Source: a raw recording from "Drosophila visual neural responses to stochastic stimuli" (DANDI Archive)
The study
The authors alter ion channel expression in single neuron types of the fly's motion-detection circuit and ask how the timing of excitatory and inhibitory inputs sets the speed tuning of motion detection. Tm3 cells are medulla neurons that excite T4, the direction-selective cells for moving light edges.

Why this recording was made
It is one of many from flies with altered Tm3 channels and from controls, collected to measure the cells' visual responses. This living female has RNAi against the potassium channel slowpoke in Tm3. Two-photon imaging (930 nm) of the optic lobe; one grey panel shows ArcLight, a voltage indicator in Tm3 that dims slightly on depolarisation. Visual stimuli were used in the session, but what was shown during this clip is not stored. 195 frames, each averaging 4 raw frames, 0 to 59.69 s (about 0.31 s apart), assuming the stated 13 Hz; the series header says 3 Hz. Smoothed by 1 px, fixed contrast, enlarged 2x; scale unknown, orientation may be rotated or mirrored. Stored frames appear motion-corrected, so margins or jumps may be artefacts; bleaching is uncorrected. Stripes or uniform flicker are probably stray stimulus light. Averaging hides fast signals, and voltage changes may be too small to see.

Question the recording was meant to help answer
How does the membrane voltage of Tm3 neurons vary over time during visual stimulation when slowpoke is targeted?

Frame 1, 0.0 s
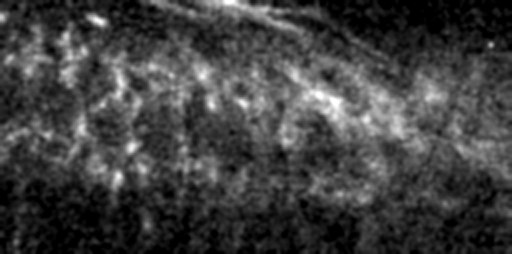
Tm3 neurons in the living fly's medulla carry ArcLight in their membranes, so the frame outlines their branches: irregular bright clumps form two bands, linked by thin neurites that show best on one side. These bands are probably Tm3 arbors in outer and inner medulla layers. Faint thin processes leave the band farther from the tissue edge, which makes that one the likelier inner band, though orientation is not recorded. The darker gaps should hold the many unlabelled neurons and glia. The bright strands along the tissue's edge look more like sheath or trachea than Tm3 arbor.

From other work, brightening hyperpolarises L1, which releases glutamate onto Tm3 in layers M1 and M5. Tm3 depolarises to light ON, but this sign inversion is not one synapse: glutamate-gated chloride channels and GABA receptors both contribute (PMC6845231). Tm3, probably cholinergic, then excites T4 dendrites in layer M10, along with Mi1 and offset inhibitory inputs (PMC5435463), and T4 reports moving bright edges.

The RNAi targets slowpoke, the BK channel, which opens with calcium and depolarisation and lets potassium out, helping repolarise the cell. Losing it could prolong or reshape Tm3 responses and so shift T4's speed tuning; knockdown itself is not visible here.

For now the arbors look intact, without obvious blebbing. Brightness differences between branches mostly reflect how much labelled membrane lies in the plane, so one frame cannot give Tm3's voltage; only dimming or brightening over time could.

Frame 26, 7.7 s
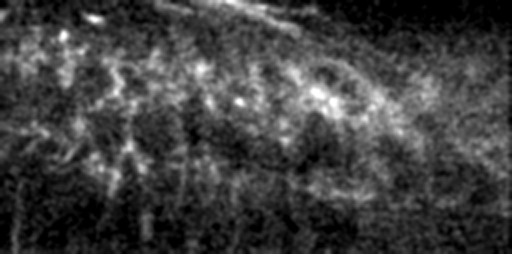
The Tm3 arbors stay in place with no lasting brightening or dimming, so this interval shows no voltage response I can identify. Thin processes below the lower band seem to come and go, and a rim seems to sharpen around a dark oval among the brighter upper arbors. Averaging neighbouring frames shows both throughout: these are faint, fixed neurites and a fixed gap, blurred in single frames by photon noise and tiny sideways jitter. The thin processes are probably Tm3 axons, since Tm cells send axons out of the medulla toward the lobula (PMC6797552).

Depolarisation should dim ArcLight slightly along a branch without changing its outline. Light also reaches the detector from the stimulus: the haze at 1.2 s and the stripes from about 1.9 to 6.9 s cover unlabelled tissue too, and broad swings return near 7 s. Those shifts probably mark different parts of the visual stimulus, so Tm3 may well be responding. But single frames scatter by about 4% in arbor brightness, and BK channels typically shape voltage over milliseconds to tens of milliseconds, too fast for these averaged frames to resolve.

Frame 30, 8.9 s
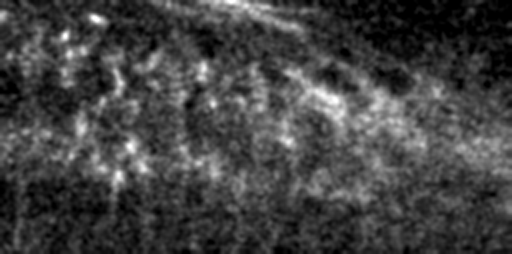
The Tm3 arbors hold the same shape and position between 7.7 and 8.9 s, and I can't isolate a voltage response. Single frames suggest otherwise: two bright spots in the thick upper structure seem to merge, the linking neurites fade and the lower clumps look more compact. These differences are no larger than photon noise on an unchanging scene, so they show neither growth nor movement in depth. ArcLight in any case reports the voltage of membrane already there; depolarisation could dim these branches but would not redraw them.

The rimmed dark oval likewise persists beside the thick structure, with a darker patch nearer the tissue edge. The oval could be an unlabelled cell body or a trachea; a Tm3 soma outlined by its labelled membrane is also possible.

The gap between the bands does brighten at 8.9 s, down to a straight boundary crossing unlabelled tissue, while the tissue nearer the edge darkens. Light that follows scan lines rather than cells is stray stimulus light, not Tm3 hyperpolarisation. Its swings do suggest that the light reaching the fly's eye is changing. Any effect of slowpoke knockdown remains unresolved.

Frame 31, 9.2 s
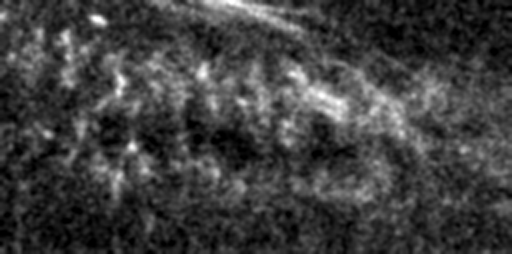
The light falling on the tissue switches within about 0.3 s while the Tm3 arbors stay as they were; I see no voltage response I can separate from it. The space between the two bands darkens sharply, and the tissue-free area outside the edge brightens. Depolarisation dims ArcLight only in Tm3 membrane, and by a few percent, so this is stray stimulus light, now falling on other scan lines.

The dark ovals beside the thick slanting structure look filled in and fine strands stand out near the tissue edge, but these changes lie within photon noise. The rim and the strands are fixed features that one frame samples poorly, so there is no sign of cells moving or of the plane changing depth.

Parts of the lower band also look dimmer. Measured against the unlabelled tissue in the same scan lines, the band's own signal is unchanged within the roughly 4% that a single frame can resolve, so lost stray light explains the dimming without Tm3 depolarising. A smaller response would pass unseen, and the frame says nothing yet about slowpoke.

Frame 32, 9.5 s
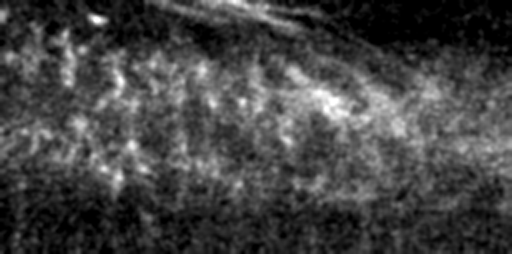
The Tm3 arbors keep their shape through this 0.3 s as well, still with no voltage response I can identify. On the side of the medulla where the linking neurites show best, an upper branch looks more like a continuous rod than a row of beads, and below it a hooked process looks crisper. Both were already there at 9.2 s, and the differences are within photon noise. They are stable Tm3 neurites: the upper branch is a chain of swellings, and the hooked process bends in the upper band and sends a tail toward the lower one.

The dark gap beside the thick slanting structure is also a standing feature, so its clearer look here says nothing about cells moving or about depth.

The space between the bands brightens again while the tissue-free area outside the edge darkens, reversing the last change. Because unlabelled gaps brighten as much as the branches, this is stray light moving through the scan, not Tm3 hyperpolarising. If it comes from the stimulus, the fly's eye is seeing light that changes within a fraction of a second, about as fast as these frames can follow. Slowpoke's effect stays unresolved.

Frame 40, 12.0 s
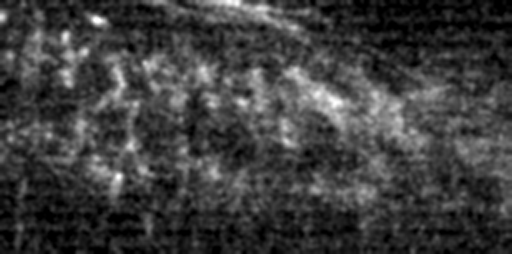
The Tm3 arbors keep their layout through these 2.5 s, with no sustained voltage response I can identify. The thick slanting structure looks slightly dimmer at 12.0 s, as depolarisation would make it, but it varies as much between neighbouring frames, and the unlabelled space beneath it darkens too. Changing stray light explains this more simply. That light changes character here: broad swings give way near 11.7 s to fine stripes reaching outside the tissue, probably one part of the stimulus ending and another starting.

On the side with the linking neurites, the hooked upper branch continues into a thin process running toward the bright clump in the lower band. It is there throughout, fainter than its neighbours, and is probably a Tm3 axon or its side branch. In other work, Tm cells run through the medulla's depth this way (PMC6797552): L1 contacts Tm3 in outer layers, and Tm3's inner terminals contact T4 dendrites.

The neighbouring upper branch is a stable chain of swellings. Beads of this kind, present from frame to frame, are ordinary for such neurites and not evidence of damage from slowpoke RNAi.

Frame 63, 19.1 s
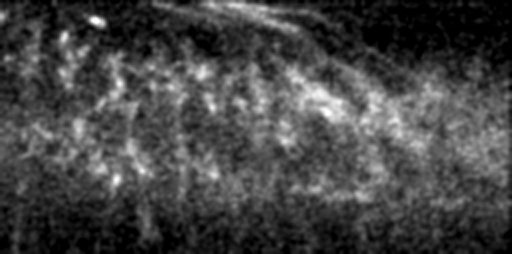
The Tm3 arbors hold their layout for these 7 s, again with no voltage response I can separate from background. The linking neurite between the bands stays in the same place and joins a bright spot in the lower band. Its changing sharpness is what photon noise does to so thin a process, so this is a stable Tm3 neurite, probably an axon.

The dark oval beside the thick slanting structure also keeps its place and rim throughout; its apparent narrowing at 19.1 s is within noise. It is a fixed unlabelled structure, such as a trachea or cell body, rather than a gap that forms and closes.

The stray light stays in fine stripes until about 17 s, then returns to broad swings, so the two patterns have each lasted about 5 s. By 19.1 s it brightens the tissue beyond that structure and the gaps between the bands, while the tissue-free area is dark. Hyperpolarised Tm3 would brighten only its own membrane, and slightly, so light confined to part of each scan is the likelier cause. The regular switching points to a repeating stimulus that Tm3 would be following. Slowpoke's effect remains unresolved.

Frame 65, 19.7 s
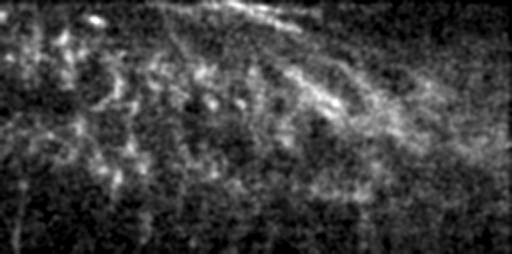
The Tm3 arbors hold still over these 0.6 s, and no voltage response stands out. The thick slanting structure looks like two close, parallel strands at 19.7 s, and the dark oval between it and the neighbouring strand is distinct. The split is within photon noise for this structure, and the oval is a lasting feature, so neither shows a branch dividing or the plane changing depth. Because the structure runs parallel to the edge strands, it may not be Tm3 arbor at all, and sheath or tracheal wall remains possible.

On the side with the linking neurites, the hooked upper process keeps its curve and its tail toward the lower band; the beads it showed earlier were grain rather than damage.

Unlabelled gaps between the bands darken as the tissue-free area brightens. Depolarised Tm3 would dim only its own membrane, and slightly, so this is shifting stray light. During such swings the light reaching the eye probably changes several times a second, and Tm3's own response must be sought beneath that background. Slowpoke's effect remains unresolved.

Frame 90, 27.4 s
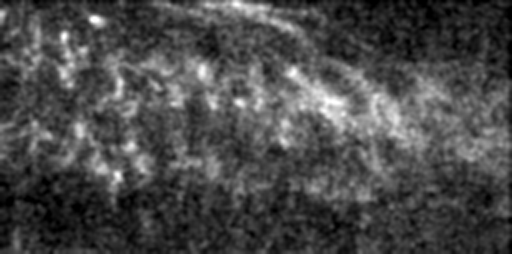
The Tm3 arbors keep their layout over these 8 s, and I see no sustained voltage response. The thick slanting structure varies between slender and diffuse in single frames, but its averaged outline does not change: one broad band with a rimmed dark oval beside it. The two-strand look was therefore photon noise, not a branch dividing or tube walls coming into the plane.

The oval between this structure and its neighbouring strand stays put. It probably holds something fixed and unlabelled, such as a cell body or a trachea, with labelled membrane or sheath around it.

The bright spot where the linking neurite meets the lower band waxes and wanes without a trend, so I don't read it as Tm3 polarising. The stray light returns to fine stripes from about 22 to 27 s, then swings broadly again: by 27.4 s the gaps between the bands brighten together with the branches, down to a straight boundary. That keeps the pattern of about 5 s each, as a repeating stimulus would. A change in Tm3's voltage of a few percent in ArcLight could still be hidden, and slowpoke's effect remains unresolved.

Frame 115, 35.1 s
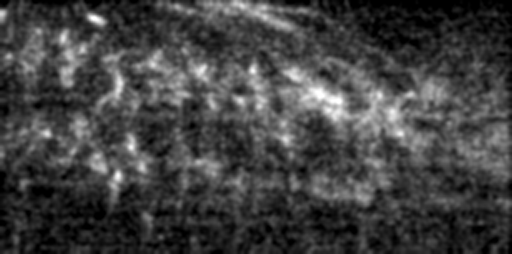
The Tm3 arbors keep their layout for nearly 8 s, again with no voltage response I can isolate. On the side with the linking neurites, the hooked upper process looks short and beaded in some frames and longer in others, and is a smooth hook at 35.1 s. Averaging neighbouring frames gives the same hook and tail each time, so this is one stable Tm3 branch seen through photon noise, not a neurite moving through the plane.

Short thin processes below the lower band also lie in fixed places, spaced fairly evenly along it. In other work, Tm axons leave the medulla for the lobula (PMC6797552), so if that band is the inner one, these are probably Tm3 axons on their way out, repeated along the medulla.

The space between the bands darkens by 28.6 s and has refilled by 31.4 s as the stray light swings; from about 32 s the swings stop and fine stripes cross tissue and empty space alike. That is a change in the stimulus light rather than Tm3 polarising. The upper arbors average some 2% brighter than in the previous 8 s, too close to noise to call a voltage change, so slowpoke's effect remains unresolved.

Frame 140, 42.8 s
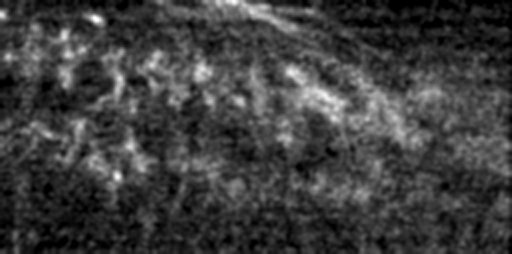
The Tm3 arbors hold their layout for another 8 s, and no voltage response stands out. The hooked upper process and its thin tail toward the lower band are present throughout, as is a curved process in the lower band nearby. Both look clearer in some frames than others, which photon noise explains; they are stable Tm3 neurites, and whether the two belong to one cell can't be told.

The thick slanting structure looks weaker and blurred at 41.5 s, as depolarisation might make it. But the unlabelled tissue around it is lit by extra stray light then, which lowers its contrast, and its own shape is unchanged by 42.8 s.

The stripes last until about 37 s, the broad swings until about 42 s, and then stripes return. During the swings, tissue below the lower band, where there is little Tm3 membrane, brightens diffusely by 40.3 s. Hyperpolarised Tm3 could not do that, so it is stray light. What the swings offer is a rough record of when the stimulus brightens, against which Tm3's ArcLight could be tested. Any effect of slowpoke knockdown stays unresolved.

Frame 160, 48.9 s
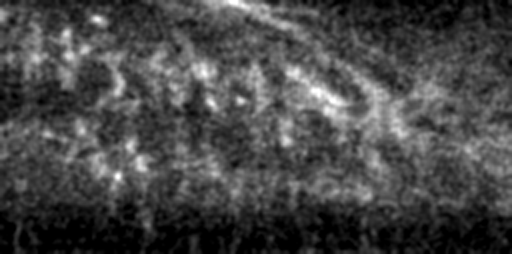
The Tm3 arbors keep their layout for these 6 s, again with no voltage response I can isolate. At 48.9 s the thick slanting structure looks sharper and the dark oval beside it has a clear rim, but both keep the place and outline they have in neighbouring frames. This is a fixed unlabelled cell body or trachea, more visible in one frame by chance, and not a change of depth.

The hooked upper process keeps its curved tail, and the thin link from its other side runs to the bright spot in the lower band. Both are stable Tm3 neurites, so the hook is probably a fork with two limbs heading inward.

The stray light stays in fine stripes until about 47 s, then swings. By 48.9 s tissue below the lower band is dark under a straight boundary while everything above, unlabelled gaps and tissue-free area included, is bright. Tm3 polarisation would not follow such a line. Faint thin processes remain visible in the darkened strip, which supports their being labelled neurites, probably outgoing axons. Slowpoke's effect remains unresolved.

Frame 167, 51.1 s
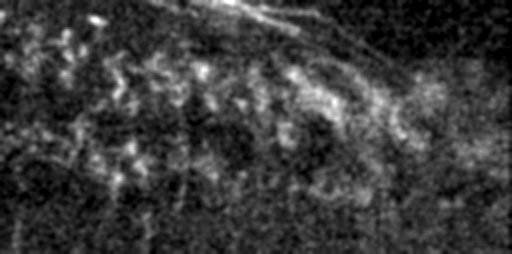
The Tm3 arbors keep their layout over these 2 s, again with no voltage response I can isolate. The gap beneath the thick slanting structure is much darker at 51.1 s, while the lower strip, dark at 48.9 s, has brightened. The strip switches back and forth on the way (lighter by 49.5 s, dark at 50.5 s, lighter again), so this is stray light moving through the scan rather than Tm3 polarising. The clumps beside that gap stay bright when it darkens, as expected of labelled membrane.

The thick structure and its rimmed oval keep their outline within noise. The hooked upper process seems to close one side of a ring at 50.8 s; the ring is the dark space between it and the neighbouring beaded branch, a lasting unlabelled profile that the two neurites border. That does not change the reading of the hook as a neurite heading inward.

Thin processes below the lower band keep their old places, including one running down from the band itself, as stable outgoing axons would. With light changing this fast, Tm3's voltage should be changing too, but single frames are too noisy to show it. Slowpoke's effect remains unresolved.

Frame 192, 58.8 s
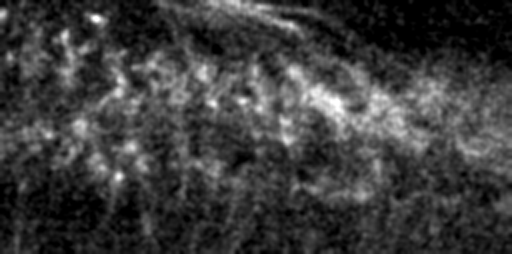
The Tm3 arbors keep their layout to nearly the end of the clip, with no voltage response I can isolate. In the lower band below the hooked process, a Tm3 clump looks drawn out in some frames and compact in others. A real change lasting seconds would carry over from each frame to the next, and it does not, so the clump is one fixed structure, probably a swelling where fine branches meet, seen through photon noise.

The hooked process keeps its curve, and its thin tail slants toward that clump. Averaged over frames the tail fades just short of it but stays above the background, so continuity is likely though unproven. This favours a neurite heading inward from the upper arbor to the lower one, as a Tm3 cell must run.

The dark gap beneath the thick structure partly refills by 58.8 s as the strip below the lower band darkens, which fits shifting stray light. The stripes of about 52 to 57 s again gave way to broad swings. Thin processes persist below the band, probably outgoing axons. Slowpoke's effect remains unresolved; it would need branch-by-branch traces aligned to the stimulus and compared with controls.

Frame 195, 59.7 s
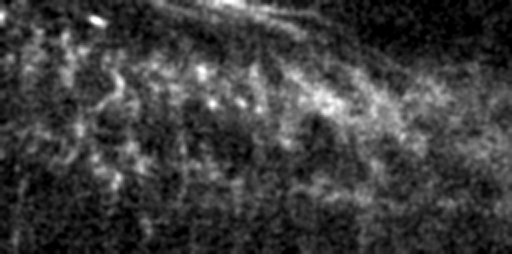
The Tm3 arbors end the clip in the layout they began with, and averages of the first and last 10 s show the same neurites, bright spots and dark gaps. Arbor brightness shows no net change either, which argues against marked bleaching or slow depolarisation. The small changes of the last second (the clump under the hooked process narrowing, the spot at the lower band's edge turning two-lobed) are within photon noise. The hooked process remains one Tm3 neurite heading inward, with a faint gap before the clump.

The thick structure looks slightly dimmer overall, but the unlabelled space beneath it darkens too, and the strip below the lower band brightens, darkens and partly brightens again within a second, as stray light does.

Pooling the clip shows what single frames hide. In frames when the light is varying and brightest, arbors are about 3% dimmer than when it is darkest, compared with unlabelled tissue in the same scan lines. This occurs in the same frame but not 0.3 s earlier or later. The sign fits Tm3 depolarising to light, so a response is probable. It is not proven: the edge strands give a similar, noisier value, so an optical cause remains possible. Slowpoke's effect stays unresolved.

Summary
From other work, brightening hyperpolarises L1 and, through glutamate-gated chloride channels and GABA receptors, lets Tm3 depolarise (PMC6845231). Tm3 then excites T4, which combines differently placed inputs to detect moving bright edges (PMC5435463). Slowpoke (BK) channels normally let potassium out during depolarisation, so losing them could prolong or reshape Tm3's signal.

Here, labelled Tm3 membrane forms two bands joined by thin neurites, probably outer and inner medulla arbors. This layout is fixed from 0.0 to 59.7 s: averages of the beginning, middle and end match. A hooked upper process keeps its curve and sends one limb toward a clump and another toward a bright spot in the lower band. Its beaded and smooth looks in single frames are photon noise, and movement is limited to tiny sideways jitter. What does change is stray light that follows scan lines through labelled and unlabelled tissue. It alternates between broad swings and fine stripes, about 5 s each, probably following the stimulus.

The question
By eye, no frame shows a voltage change in Tm3. Pooled, there is a probable one. Among 99 frames from the light-varying periods, the arbors are 2.9 ± 0.7% dimmer in the brightest quarter than in the darkest, after subtracting the unlabelled background in the same scan lines. The link exists in the same 0.3 s frame and not one to three frames earlier or later. It tracks light across the whole frame rather than in a branch's own scan lines, which argues against a simple detector effect. Dimming with light is what ArcLight should do if Tm3 depolarises to brightening. A second knockdown fly shows the same (2.4 ± 0.5%), while a third, noisier one does not (0.5 ± 1.3% the other way). The edge strands, which may not be Tm3, give 3.0 ± 1.8%, so a shared optical effect is not excluded. There is no slow trend. The one control recording opened had too little signal to compare, and averaging hides repolarisation kinetics, so slowpoke's effect cannot be judged.

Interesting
1. Thin processes below the lower band are fixed and fairly evenly spaced, and two other flies with this knockdown show them too. Tm axons leave the medulla for the lobula (PMC6797552), so these are probably Tm3 axons, making that band the inner one. Confidence is high that they are stable neurites, moderate that they are outgoing axons. A layer marker or sparse labelling of single Tm3 cells would test this.

2. A rimmed dark oval beside the slanting structure stays in place for the whole minute. It could be a trachea, an unlabelled cell body, or a Tm3 soma outlined by its membrane. I can't choose between them; nuclear, glial and tracheal markers would.

3. Arbors are also slightly dimmer (1.4 ± 0.4%) during the striped periods than during the swings. If real, Tm3 may sit at a more depolarised average level there, but a leftover effect of the background light is as likely. Aligning the raw frames to the logged stimulus, with a voltage-insensitive membrane marker as control, would separate the two.

